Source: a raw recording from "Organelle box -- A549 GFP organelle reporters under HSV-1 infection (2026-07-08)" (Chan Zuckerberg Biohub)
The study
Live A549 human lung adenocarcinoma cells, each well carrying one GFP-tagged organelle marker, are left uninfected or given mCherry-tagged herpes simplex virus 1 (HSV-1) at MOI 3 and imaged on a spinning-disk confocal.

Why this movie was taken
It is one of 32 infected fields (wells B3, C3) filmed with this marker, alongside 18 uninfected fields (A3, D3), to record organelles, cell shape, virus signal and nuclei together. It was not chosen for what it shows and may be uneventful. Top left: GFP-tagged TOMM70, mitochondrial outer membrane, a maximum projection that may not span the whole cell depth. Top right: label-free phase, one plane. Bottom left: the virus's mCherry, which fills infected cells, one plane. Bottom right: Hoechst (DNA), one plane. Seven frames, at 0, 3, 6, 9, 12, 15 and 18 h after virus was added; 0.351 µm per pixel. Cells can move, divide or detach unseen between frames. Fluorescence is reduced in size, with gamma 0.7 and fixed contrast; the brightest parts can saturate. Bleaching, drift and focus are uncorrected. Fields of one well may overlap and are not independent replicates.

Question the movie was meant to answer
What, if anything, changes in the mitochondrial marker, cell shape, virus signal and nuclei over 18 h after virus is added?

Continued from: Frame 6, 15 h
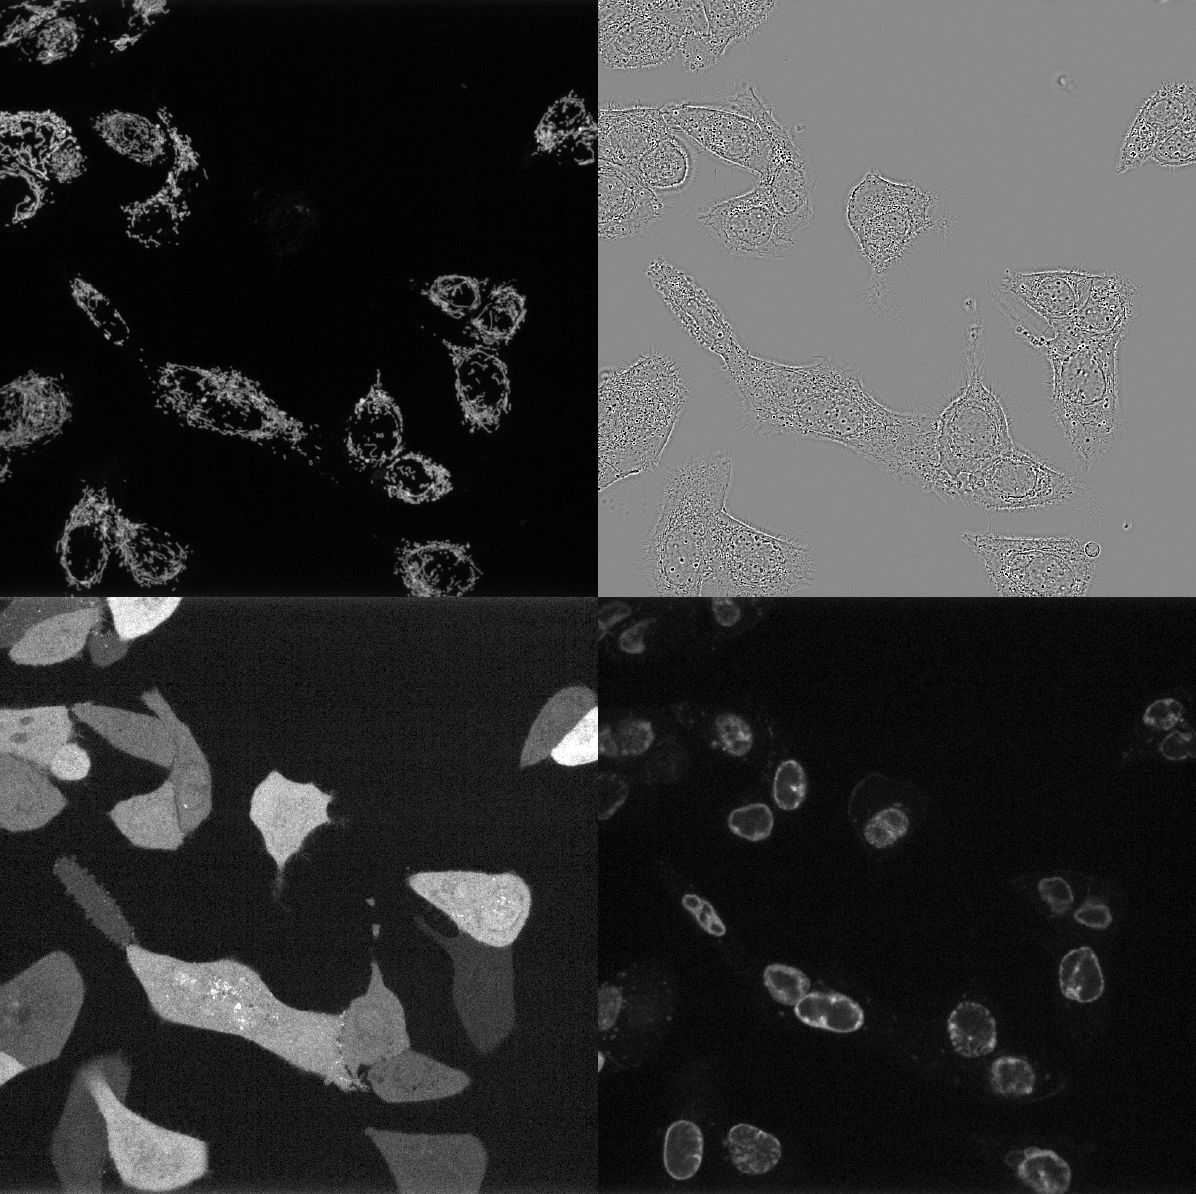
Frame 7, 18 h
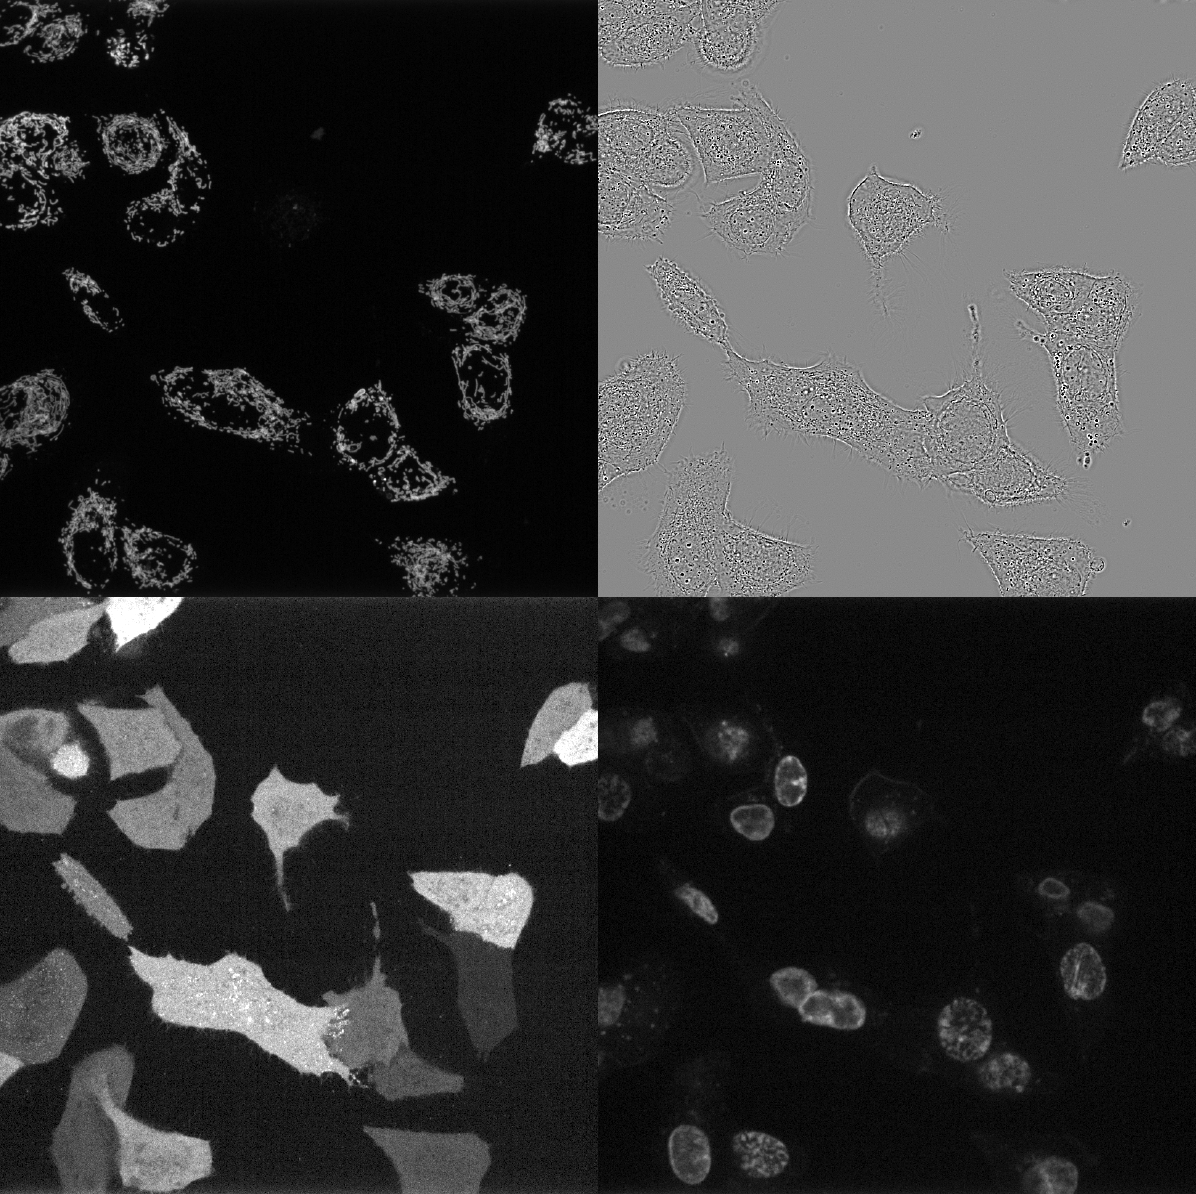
Infection keeps advancing without clear cell loss, but reporter output is no longer rising everywhere: late starters such as the upper stretched cell still brighten, while several earlier cells level off or dim slightly. Cell boundaries may also be changing. In the upper-left cluster, the curved cell and its lower neighbour had different mCherry levels and a sharp border at 15 h; the brighter has now fallen, the dimmer has risen, and only a short slit remains between two separate nuclei. Cytoplasmic mixing through virus-induced fusion is plausible, though overlap or converging expression could look similar. The upper-right pair again shows a faint boundary, supporting two separate cells.

The upper stretched cell has gained puncta. Reporter-bright streaks mark the two-nucleus body's contact with the formerly triangular cell, probably interdigitating protrusions, since their brightness step persists. That third cell has spread again, and its nucleus is larger with chromatin in coarse clumps, consistent with advancing replication, though focus contributes.

TOMM70 now marks shorter pieces and dots in the upper-left cells too, suggesting local fission. One small cell at the upper-left edge has rounded around compact DNA, with mitochondria in separate dots, so it may be dying or rounding for another reason. Threads survive in the upper-right pair and the cell below. TOMM70 also dims in uninfected fields, so bleaching probably explains much of its loss.

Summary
HSV-1 delivers its genome to the nucleus, where viral transcription and replication remodel chromatin while reporter fills the cell. At 0–3 h mCherry stayed at background, as a late division finished and TOMM70-marked threads lengthened in several cells. At 6 h one cell was faintly positive and three barely so, one nucleus already had chromatin drawn around dark pockets, and many cells had narrowed, one leaving retraction fibres. By 9 h many cells expressed reporter, at very different levels, and several nuclei had chromatin rims around dark interiors, probably replication compartments. Expression reached most cells by 12 h and rose through 15 h; by 18 h late starters still brightened while several earlier cells levelled off or dimmed slightly. Some nuclei became coarsely clumped from 12 h. After the 6 h retraction, shape changes were reversible and individual: cells spread, branched and retracted without wholesale rounding. Mitochondria stayed mainly perinuclear, with shorter pieces in some cells from 12 h and more by 18 h. This fits productive infection of still-attached cells, although virion production was not measured.

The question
Largely answered at the level of fields. Virus signal is absent at 0–3 h, first visible at 6 h, widespread by 9–12 h and strong but uneven at 15–18 h. Nuclei change from textured ovals to rimmed, hollow-looking or clumped forms, first in one nucleus at 6 h and in several from 9 h; such rims were essentially absent from three uninfected fields, though one focal plane limits counts. Cell cover fell from 53% to 45% between 3 and 6 h and fell in two other infected fields, whereas three uninfected fields kept filling. Detected nuclei rose by about 40–120% over 18 h in the uninfected fields but hardly changed in the infected ones, so division probably stalled. TOMM70 threads lengthened by 3 h in infected fields only, then broke into shorter pieces. By 18 h the share of short pieces was only back near its 0 h level and no higher than in uninfected fields, so this is loss of the early elongation more than general fragmentation. Other studies report elongated, branched mitochondria (PMC9262197) or fragmentation (PMC8609356), depending on cell type. TOMM70 dimmed by 29% here and 18–24% in uninfected fields, so most of that is probably bleaching. Fields from one well are not independent, which limits how firmly these differences can be assigned to HSV-1.

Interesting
1. The lower stretched body's two nuclei trace to separate cells at 0–6 h: one daughter of the division and its neighbour. They closed from about 39 µm apart at 6 h to 21 µm at 9 h and shared one evenly labelled body from 12 h. With the vanished border in the upper-left cluster at 18 h, this suggests local virus-induced fusion. Confidence is moderate for the first and low for the second, given 3 h gaps and possible overlap. Test with a membrane dye, faster imaging and mixed cytoplasmic labels.

2. Nuclear remodelling and reporter brightness separate. One upper-left nucleus is remodelled at 6 h before its cell has measurable mCherry, and the right-hand cell below the upper-right pair has a rim by 9 h yet stays dim, with a plateau from 12 h. Reporter output may be uncoupled from replication. Confidence is moderate; stain ICP4, ICP8 and a late protein in the same cells.

3. One lower-left cell goes from a rim at 9 h to coarse clumps by 12 h, and the formerly triangular cell does so by 18 h, while other nuclei stay smooth-rimmed. These may be infection stages. Confidence is low to moderate; test with z-stacks, ICP8 staining and a viral polymerase inhibitor.

